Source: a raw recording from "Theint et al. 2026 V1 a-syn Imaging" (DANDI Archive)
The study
Thy1-jRGECO1a mice were injected in primary visual cortex (V1) with either alpha-synuclein pre-formed fibrils, which seed aggregates like those in Lewy body dementias, or a control solution. They were then imaged awake through a cranial window over the following months.

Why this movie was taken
It is one of many sessions, collected with gratings or a black screen. This one is a grating session 2 months after injection; the file does not say which injection this mouse got. Two-photon imaging of upper-layer V1, awake and head-fixed. jRGECO1a (red calcium indicator) brightens in neurons and their processes when they fire; it does not report aggregates. Left: fluorescence, fixed contrast. Right: same field, dF/F above each pixel's 30th percentile in this clip, 0% black to +92% white; faint flickering grain is photon noise. By protocol, gratings drifted in one of 8 directions for 1 s, with 3 s of gray between, shown to the opposite eye; onsets and directions are not in the file. Excerpt of 59.6 s, 150 frames, 0.4 s apart, each averaging 4 raw frames (10 Hz). Pixels 1.1 µm. Rigidly aligned; motion in depth remains; bleaching uncorrected. Possibly rotated or mirrored; unselected, may be uneventful.

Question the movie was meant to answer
Which neurons change their activity while gratings are shown, when, and by how much?

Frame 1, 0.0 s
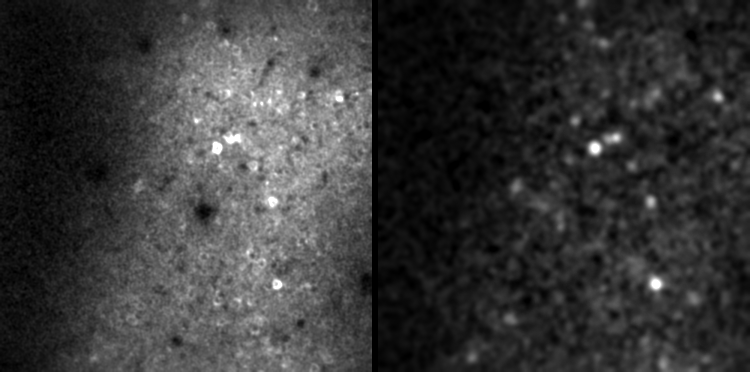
Upper-layer V1 is a sheet of mostly excitatory neurons embedded in a dense neuropil of dendrites and axons. Thalamic and recurrent inputs drive these cells, and local inhibition keeps their firing sparse. When a neuron spikes, calcium enters through voltage-gated channels and jRGECO1a brightens quickly, then fades over hundreds of milliseconds as calcium is pumped out. In mouse V1 generally, many cells prefer certain grating directions, and locomotion and arousal scale their responses, so each 1 s grating should recruit only a subset. The wider experiment asks whether seeded alpha-synuclein, normally a presynaptic protein, alters this activity. This mouse's injection is unknown, and aggregates are invisible here.

At this moment the network is sparsely active. One soma beside a close pair and another well below them stand far above their own baselines, with weaker elevations in the pair, a cell between, and one near the tissue edge of the field. Most other somata are quiet; many appear as rings because the indicator is largely kept out of the nucleus. Blood vessels, which lack indicator, probably make the dark spots. The dim flank yields too little signal to call its neurons silent. One frame cannot distinguish a grating response from spontaneous firing.

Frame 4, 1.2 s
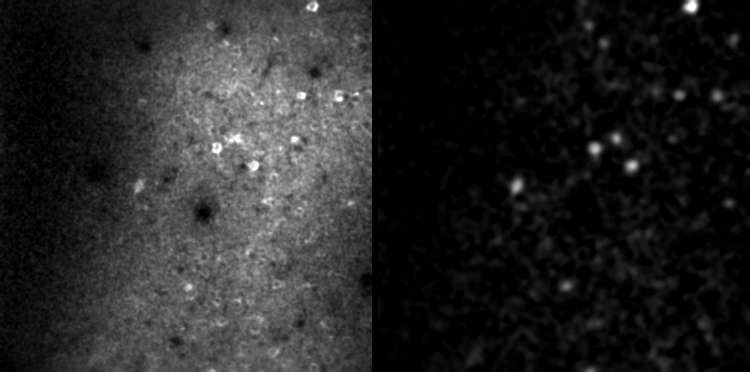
The network hands activity from one small set of neurons to another within about a second, while its background drive falls. The soma beside the close pair loses more than half its signal by 0.4 s and is at baseline by 0.8 s, then brightens again at 1.2 s, which points to two separate bursts with calcium cleared between them. The lower soma fades without a second rise. Meanwhile, one of the pair, a neuron just below it, one toward the lower field and two at the upper edge brighten by 0.4 s. By 1.2 s the lower one and one upper cell have faded, while the other upper cell is now the strongest.

The neuropil, which pools calcium from many axons and dendrites, brightens diffusely at 0.4 s and is clearly dimmer by 1.2 s. A shared input, such as a grating ending or a dip in arousal, could have waned. Because some somata strengthen as the neuropil falls, their firing is at least partly independent of that shared signal.

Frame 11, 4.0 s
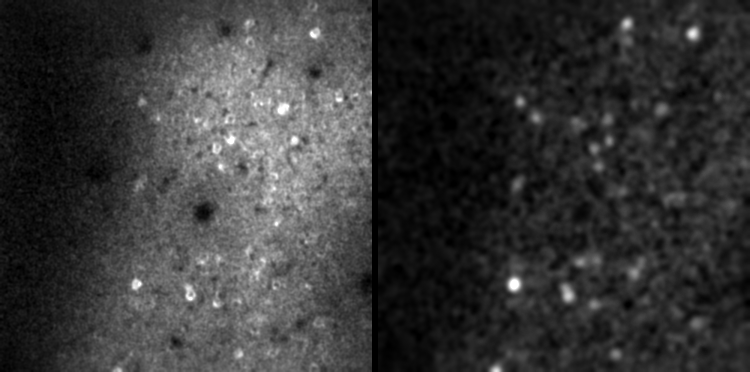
The network keeps passing activity between small groups of neurons, and by 4.0 s a broad, weaker activation joins in. A neuron up and to the side of the close pair jumps past the display ceiling between 1.6 and 2.0 s, stays there until 2.8 s, and is nearly back to baseline by 3.6 s. In Thy1-jRGECO1a mice the signal halves within about 110–180 ms of a response ending in V1 (PMC6181368), so this cell probably spiked for most of a second before calcium cleared. Another, in the lower field near its side, nearly reaches the ceiling at 2.0 s and fades in parallel. A soma cut by the lower edge stays elevated from 2.0 to 4.0 s, probably through repeated spiking. The leading upper-edge cell fades as its neighbour takes over.

Neuropil lifts modestly at 2.0 s, sinks by 3.2 s, then brightens broadly at 4.0 s as several somata rise weakly and one lower neuron strongly. This suggests shared visual or arousal-related input. The rises at 0.4 and 4.0 s are nearly one grating cycle apart; the one at 2.0 s falls between them, so it could be an offset response or ongoing cortical activity.

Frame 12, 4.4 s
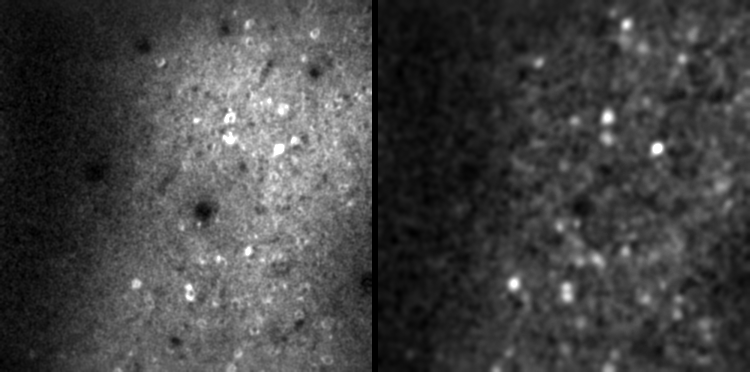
The network's shared drive strengthens, with neuropil rising from 4.0 to 4.4 s to its highest level so far while the leading neurons change. A soma to the side of the close pair jumps past the display ceiling and another just above the pair nearly joins it, fast enough to suggest new spike bursts. The lower neuron stays high though slightly weaker. At the upper edge the leading cell drops while another strengthens, and the soma cut by the lower edge also weakens.

Some ring-shaped somata vanish from the raw fluorescence as others appear, but the vessels and small dark gaps around them stay in place and in focus. Most of this turnover is therefore probably calcium rather than tissue moving in depth: with a half-decay of about 110–180 ms (PMC6181368), a cell that stops spiking can fade from view within one 0.4 s step, and a quiet cell can stand out as a ring only once it fires. This lift peaks 4.0 s after the one at 0.4 s, which matches the grating cycle, although two peaks cannot exclude arousal.

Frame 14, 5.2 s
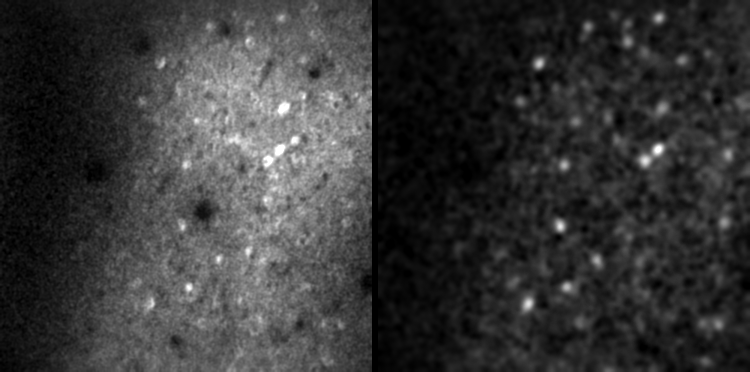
The network's shared drive subsides while a few neurons stay strongly active. Neuropil dims steadily from 4.4 to 5.2 s, and at 4.8 s most of the same ring-shaped somata are still in focus, so this fall is probably a real loss of synaptic and dendritic activity, perhaps as a visual or arousal-related input ends. The soma that passed the display ceiling stays there at 4.8 s and is only slightly weaker by 5.2 s. That is too long for one brief burst seen with so fast an indicator, so it is probably still spiking. A neuron beside the large central vessel and one in the upper field strengthen as neuropil falls, so their firing probably does not simply follow the shared signal.

The turnover by 5.2 s is abrupt. The strong cells just above the pair and in the lower field lose most of their signal, while a soma touching the brightest cell rises steeply. The tissue blurs slightly in this step, so the mouse may be starting to move, but the vessels and dark gaps around these cells keep their places. Spiking that stops in some cells and starts in others is the likelier explanation.

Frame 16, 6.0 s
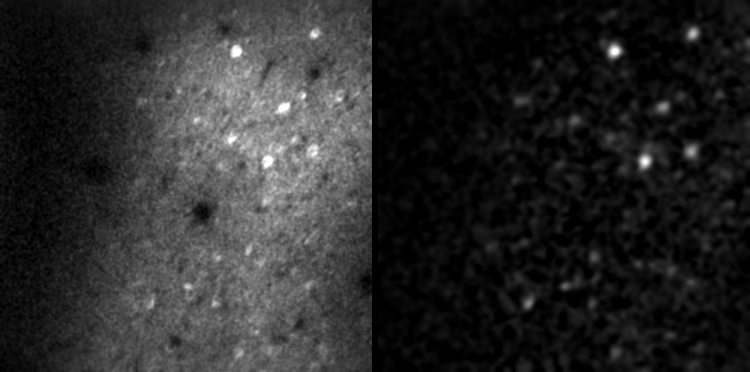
Background drive keeps falling while a few neurons fire strongly, leaving V1 much sparser. Neuropil dims at 5.6 s and again by 6.0 s, consistent with waning visual or arousal-related input. Of the two touching somata near the centre, the dimmer passes the display ceiling at 5.6 s and stays high at 6.0 s, which probably needs continued spiking. Its partner fades and is gone by 6.0 s.

Two upper-edge neurons, already visible as faint rings at 5.6 s, brighten sharply by 6.0 s, making real spiking likely.

Other cells fall silent as drive wanes. The neuron beside the large vessel, which had strengthened at 5.2 s, drops sharply at 5.6 s, as expected within 0.4 s of its firing ending. One lower neuron drops at 5.6 s and returns, weaker, in the same place at 6.0 s, perhaps with a second small burst.

The somata smear diagonally at 6.0 s, so the mouse probably moved and its arousal may have changed. This blurs individual cells at that moment but leaves the field in register. No grating onset can be inferred.

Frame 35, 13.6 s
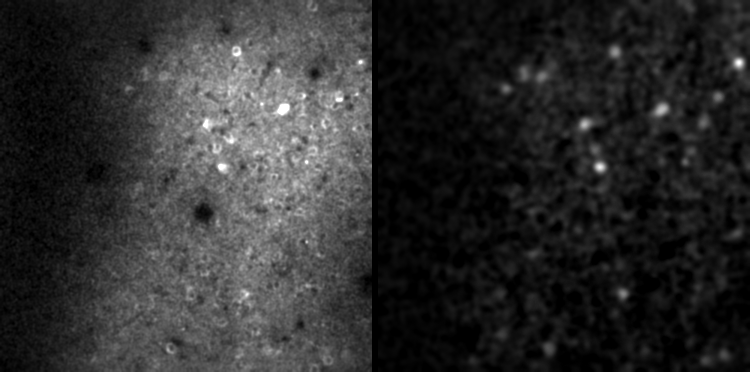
The network swings between near-quiescence and brief shared activation, with different neurons joining each time. Activity collapses by 7.2 s, rises diffusely through the neuropil at 8.4 s, then sinks to or below baseline almost everywhere at 9.6 s and again by 12.4 s. Many ring-shaped somata stay sharp during these lulls, so the losses are probably real drops in synaptic drive and spiking, not just cells leaving focus.

The brighter central neuron stays at the display ceiling until 6.8 s and then collapses by 7.2 s. It had been near that level since 5.6 s, far longer than calcium clearance alone would hold it, so it had probably kept spiking; it rises again at 8.8 s. At 8.4 s an upper-edge neuron that had faded fires again alongside one near the lower edge; both are dim by 9.6 s. A scattered set leads at 11.2 s. By 13.6 s neuropil lifts again and several other somata brighten strongly, including two above the large vessel and one at the field's side.

The 8.4 s wave follows the one at 4.4 s by one grating cycle, but the lift at 13.6 s does not fit that rhythm, so visual responses may be mixed with arousal-linked fluctuations.

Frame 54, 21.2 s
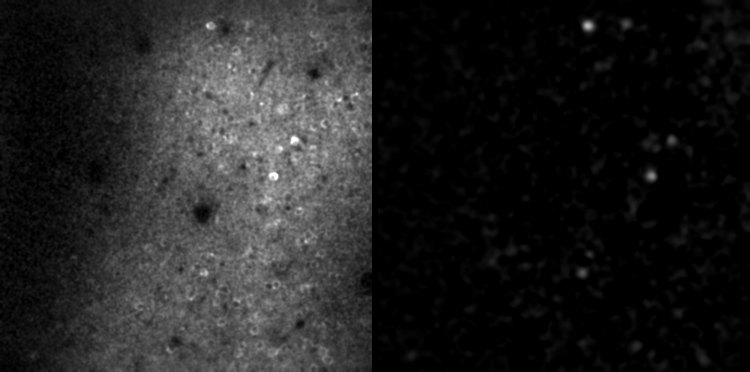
V1 keeps cycling between shared activation and sparse firing, and some neurons are recruited more than once. Neuropil falls by 14.8 s, lifts at 16.0 s, drops by 16.8 s, lifts again at 17.6 and 20.0 s, and is very low by 21.2 s, suggesting that pooled synaptic drive waxes and wanes. The lifts at 16.0 and 20.0 s are one grating cycle apart; the one at 17.6 s falls between them.

One upper-field neuron is strong at 13.6 s and again at 17.6 s, both times with raised neuropil, and is visible as a ring between. The 4.0 s spacing matches the grating cycle, but two peaks cannot establish a visual response. A neuron above it is active from 14.0 to 15.2 s and again at 18.8–19.2 s, mostly after the neuropil has fallen, so it probably follows a different input or responds later. A lower-edge neuron nearly reaches the display ceiling at 18.8 s.

Two neighbouring central neurons and two upper-edge neurons fire at 20.4–20.8 s, just after the 20.0 s lift. By 21.2 s they are fading while the neuropil is already low, so their spiking probably outlasted the shared drive only briefly.

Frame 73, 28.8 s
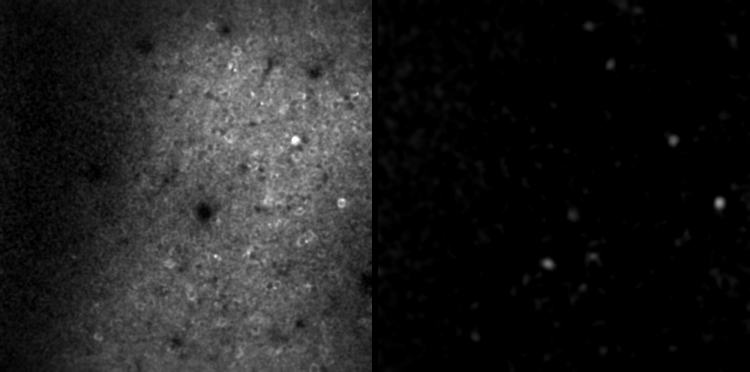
V1 fires sparsely between several small lifts of shared drive, and some neurons repeat. Neuropil lifts modestly at 21.6 s and across the field at 23.6 s, and is low by 24.4 s. From 25.2 to 26.0 s it rises mainly in the upper field, which suggests regional synaptic input. A weak lift spans the field at 28.0 s and gives way to near-baseline by 28.8 s.

A neuron beside the upper vessel reaches the display ceiling at 22.0 s together with another at the field's side, then rises again, less strongly, at 25.6–26.0 s. That interval is close to one grating cycle. A central neuron that had been bright at 20.8 s is strong again at 28.4 s and is fading by 28.8 s; the gap is close to two cycles. It stays visible as a ring between, so renewed spiking is likely.

A lower-edge neuron climbs from 23.2 s to the display ceiling at 23.6 s, during shared drive, and is nearly gone by 24.4 s, as expected once spiking stops. The soma at the field's side that stands out at 28.8 s has been growing since 28.0 s, so it probably fired rather than shifted into focus.

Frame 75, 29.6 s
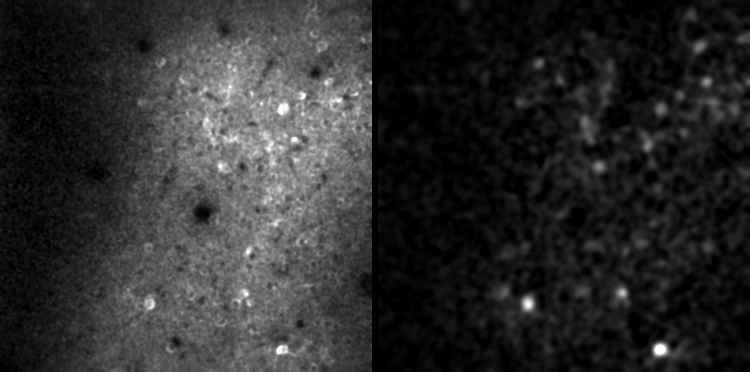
V1 swings from near-quiescence into another wave of shared drive within 0.4 s. At 29.2 s almost every neuron sits near its own baseline, then by 29.6 s neuropil brightens broadly, to a similar degree in the upper and lower field, along with many weakly elevated somata. The speed fits a volley of synaptic input, from a grating switching on or off or a rise in arousal, but one such lift cannot tell them apart. It follows the weaker lift at 28.0 s by only 1.6 s, so the two cannot both be grating onsets.

A neuron near the lower edge leads this wave. It is already raised at 29.2 s, while neuropil is low, and passes the display ceiling by 29.6 s, so a growing spike burst is likely. A large soma in the upper field is also faintly visible beforehand and brightens modestly.

Two more lower neurons jump from near baseline, one almost to the ceiling. The tissue around them keeps its focus, so abrupt bursts are the likelier cause. The central neuron and the soma at the field's side fade by 29.2 and 29.6 s, as expected after their earlier firing.

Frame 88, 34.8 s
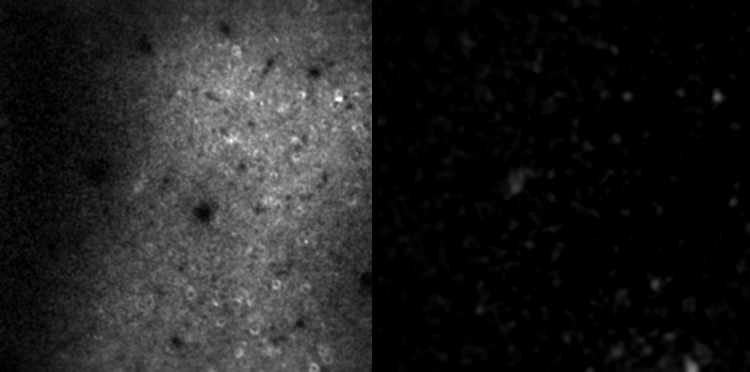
V1's shared wave collapses within 0.4 s, and sparse firing follows, with one weak rebound. Neuropil is back at baseline by 30.0 s, lifts diffusely at 32.0 s with few somata standing out, then sinks to one of its lowest levels by 34.8 s. The rebound comes 4.0 s after the lift at 28.0 s, which fits the grating cycle. The leading lower-edge neuron outlasts the big wave: it is still bright at 30.0 s and dims to a faint ring by 30.4 s, consistent with spiking that tapers off.

After the rebound, different neurons take over in turn while shared drive is low. An upper-edge cell and a central one rise together at 32.4–32.8 s, a lower one peaks at 33.2 s, and one at the upper side of the field reaches the display ceiling at 33.6 s. That last cell had been raised from 29.6 to 30.4 s, and its neighbour near the field's edge peaks at 30.4 and again at 34.4 s. Both return about 4 s later, as a cell driven by successive gratings would, but two peaks each cannot establish it. The spread of peak times suggests that cells follow different inputs or fire at different delays after a common one.

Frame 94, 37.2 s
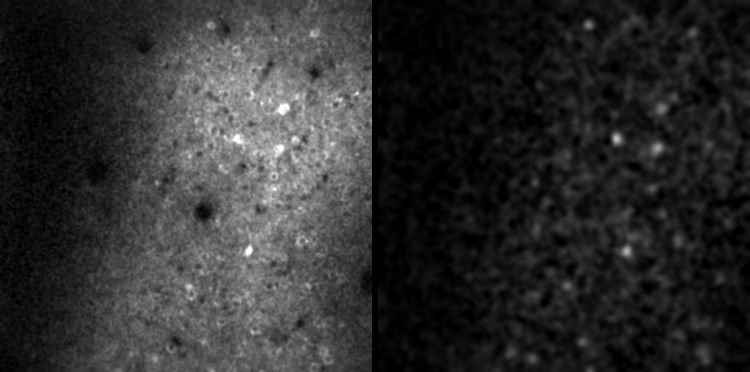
V1 climbs out of near-quiescence through two brief lifts of shared drive, with different neurons active around each. Neuropil is still at baseline at 35.2 s, brightens broadly at 36.0 s, sinks at 36.4 and 36.8 s, then rises again by 37.2 s. The first lift follows the one at 32.0 s by one grating cycle. Two lifts only 1.2 s apart cannot both be grating onsets, so the second may mark a 1 s grating switching off, or an ongoing synaptic or arousal-related fluctuation.

An upper-edge neuron gives the strongest response, peaking at 36.4 s just after the first lift. A neuron just below the large vessel stays visible as a ring from 35.6 to 36.8 s. It is strongest at 36.0 and 36.4 s, then fades, consistent with modest firing that outlasts the first lift. A lower neuron, faint at 36.4 and 36.8 s, brightens sharply at 37.2 s, as does one in the upper field that was already visible, so both probably fired with the second lift.

A soma near that upper-field neuron leads them: it brightens abruptly at 36.8 s, before the neuropil rises, and holds at 37.2 s, so it too probably fired.

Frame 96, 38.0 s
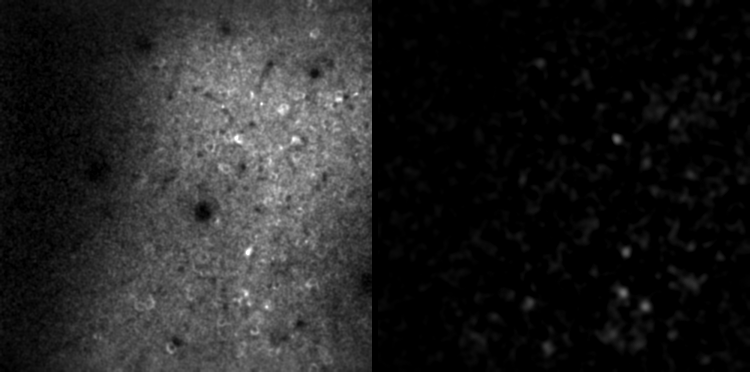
V1's second lift of shared drive collapses almost at once, leaving a few neurons firing against a quiet background. Neuropil that was raised everywhere at 37.2 s has dropped by 37.6 s and is near baseline at 38.0 s, consistent with a brief synaptic volley ending.

An upper-central neuron outlasts that volley. Already raised at 37.2 s, it peaks at 37.6 s as neuropil falls, then dims but stays visible at 38.0 s, which fits further spiking followed by calcium clearance. A lower-field neuron brightens abruptly at 37.6 s and is weaker by 38.0 s, perhaps another short burst.

The lower neuron that brightened at 37.2 s drops to near baseline at 37.6 s and partly returns at 38.0 s. The dark gaps around it do not change, so a short burst that ended with the volley, followed by a smaller one, is the likelier reading. So fast an indicator can show such a fall within 0.4 s. New rings in the lower field at 38.0 s are probably other cells becoming weakly active.

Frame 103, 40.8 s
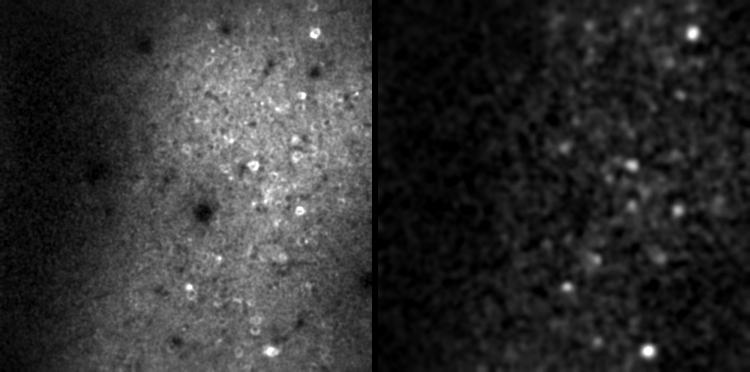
V1 moves through a small lift of shared drive into a broader one, with different neurons leading each. Neuropil stays low at 38.4 s, brightens modestly at 38.8 s, sinks by 39.2 s and rises across much of the field at 40.4 and 40.8 s, consistent with renewed synaptic input.

Two upper-field neurons lead the first lift. Both are visible at 38.0 s, so their sharp brightening at 38.8 s probably reflects spiking. One is already dimming at 39.2 s and remains a ring afterwards; the other, near the field's side, stays high until 40.0 s, suggesting longer firing. It is near baseline by 40.4 s, a fall that fits jRGECO1a once spiking stops. Another scattered set rises weakly at 39.6–40.0 s, between the two lifts.

An upper-edge neuron strengthens from 40.4 to 40.8 s, consistent with a growing burst as drive rises. A lower-edge neuron, a modest ring at 38.8 s, passes the display ceiling at 40.8 s, and a central soma brightens abruptly with it. The background around the lower-edge cell stays sharp, so firing probably explains these jumps.

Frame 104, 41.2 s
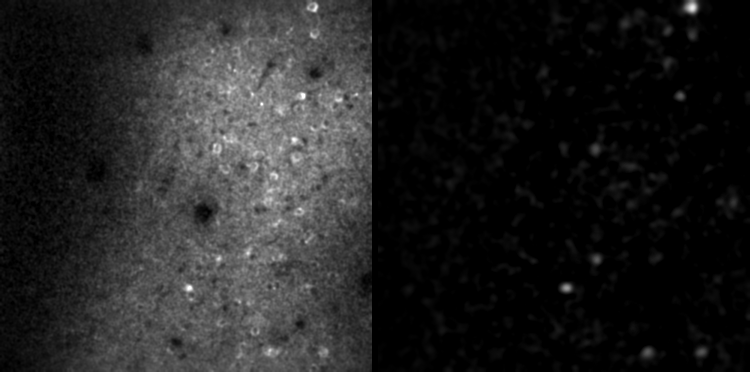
V1's shared drive collapses within 0.4 s, leaving a few neurons active against a quiet background. Neuropil that was raised across the field at 40.8 s is near or below baseline by 41.2 s, as expected if a brief volley of synaptic input had ended.

The leading upper-edge neuron, the bright central soma and the strong lower-edge neuron all dim sharply but remain as rings. With a half-decay of about 110–180 ms in V1 of these mice (PMC6181368), roughly a tenth to a fifth of a signal should survive 0.4 s, so most of this fall is what calcium clearance predicts once spiking stops. The small dark gaps around the fading lower-edge cell are unchanged, so a shift in depth is not needed.

The neuron at the extreme upper edge, already a faint ring, brightens as drive falls and its neighbour dims. It probably fired later in the same volley or follows a different input. One lower neuron stays nearly as bright, which suggests continued spiking.

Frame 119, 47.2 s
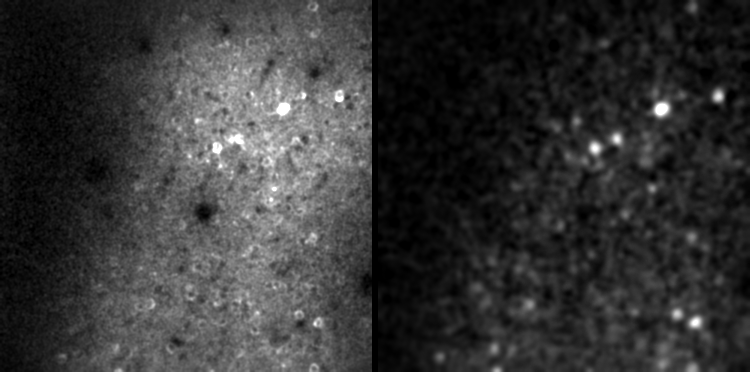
V1 stays sparsely active as different neurons fire in turn, then shared drive builds again by 47.2 s. Neuropil lifts modestly at 42.4 s, sinks at 43.2 s and ends broadly raised, most in the lower field, as several somata become strong.

The clearest repeat is a neuron near the field's side. It passes the display ceiling at 42.0–42.4 s, persists as a ring, and passes it again at 46.0–46.8 s. With its earlier bursts at 34.4 and 38.8 s, this makes four at intervals close to the 4 s grating cycle, so a visual response is likely. Below the central pair of bright cells, another neuron peaks at 43.2 s and dims gradually to 44.0 s, fitting spiking that tapers off.

A large upper-field soma, already visible at 46.4 s, brightens strongly by 47.2 s, so growing spiking is probable. One of the central pair is bright at 43.2 s and again at 47.2 s, also one cycle apart, while a separate neuron just below it is active at 45.2–46.4 s.

The tissue smears briefly between 43.6 and 44.8 s, so the mouse probably moved; changes in single cells then are less certain, and arousal may have shifted.

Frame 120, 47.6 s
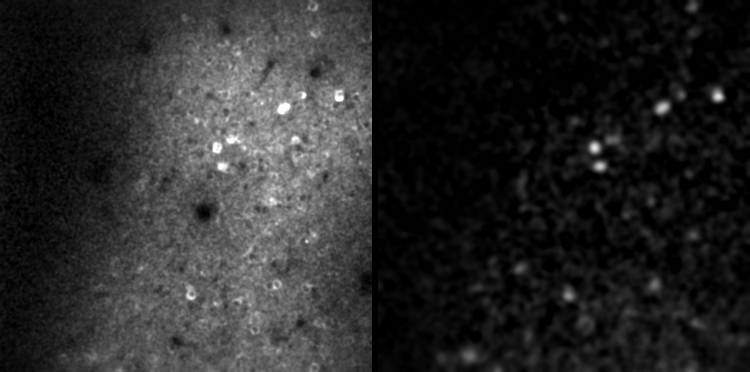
V1's shared drive falls away within 0.4 s, leaving a small group of neurons still carrying high calcium. Neuropil drops to about a third of its peak, more completely in the upper field than in the lower, consistent with a brief volley of synaptic input ending.

The large upper-field soma dims from its peak but stays bright and sharply visible. The neuron near the field's side and one of the central pair barely weaken. So fast an indicator would have lost most of its signal in 0.4 s had they fallen silent, so all three are probably still spiking.

Two strong lower-field neurons lose most of their signal instead. A vessel and small dark gaps beside them look the same in both frames, so they probably stopped firing rather than left focus. The soma just below the central pair brightens strongly in place, with its own outline and surroundings unchanged, so it probably fired as the shared drive waned. No grating onset can be inferred.

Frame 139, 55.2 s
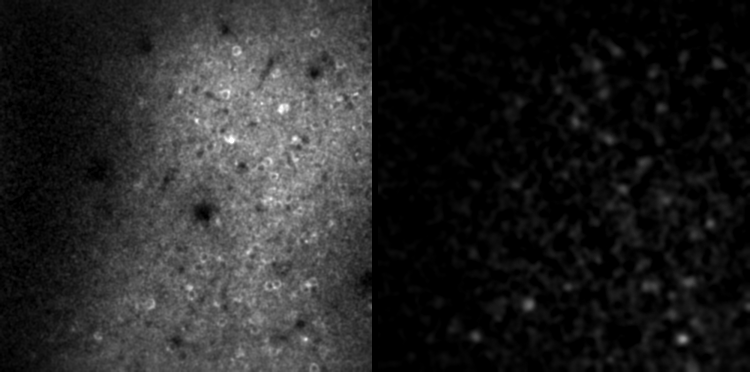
V1 goes through two more waves of shared drive, peaking near 48.4 and 52.8 s, and ends weakly active. Neuropil brightens broadly both times, nearly vanishes at 50.0 and 54.0 s, and lifts only slightly by 55.2 s, as synaptic input rises and wanes.

The best evidence for repeated firing is a neuron to the side of the central cells that remains visible throughout. It reaches the display ceiling at 48.4–48.8 s, falls by 50.0 s, is strong again at 50.8–51.2 s and at 52.4–52.8 s, then fades. Its peaks with both waves match the 4 s grating cycle, but the activity at 51 s does not fit neatly. An upper-edge neuron fires strongly only with the second wave.

Two lower neurons, bright at 48.8 s, weaken by 50.0 s, fall silent at 51.2 s and return at 52.8 s. They rise and fall with the shared drive one cycle apart, as grating-driven cells would. The large upper-field soma has fallen silent by 48.8 s. It is visible in place at 55.2 s, now much dimmer, which fits a burst that has ended.

Between and after the waves others take turns, including the field-side neuron at 54.4 s and an upper-field one at 54.8 s.

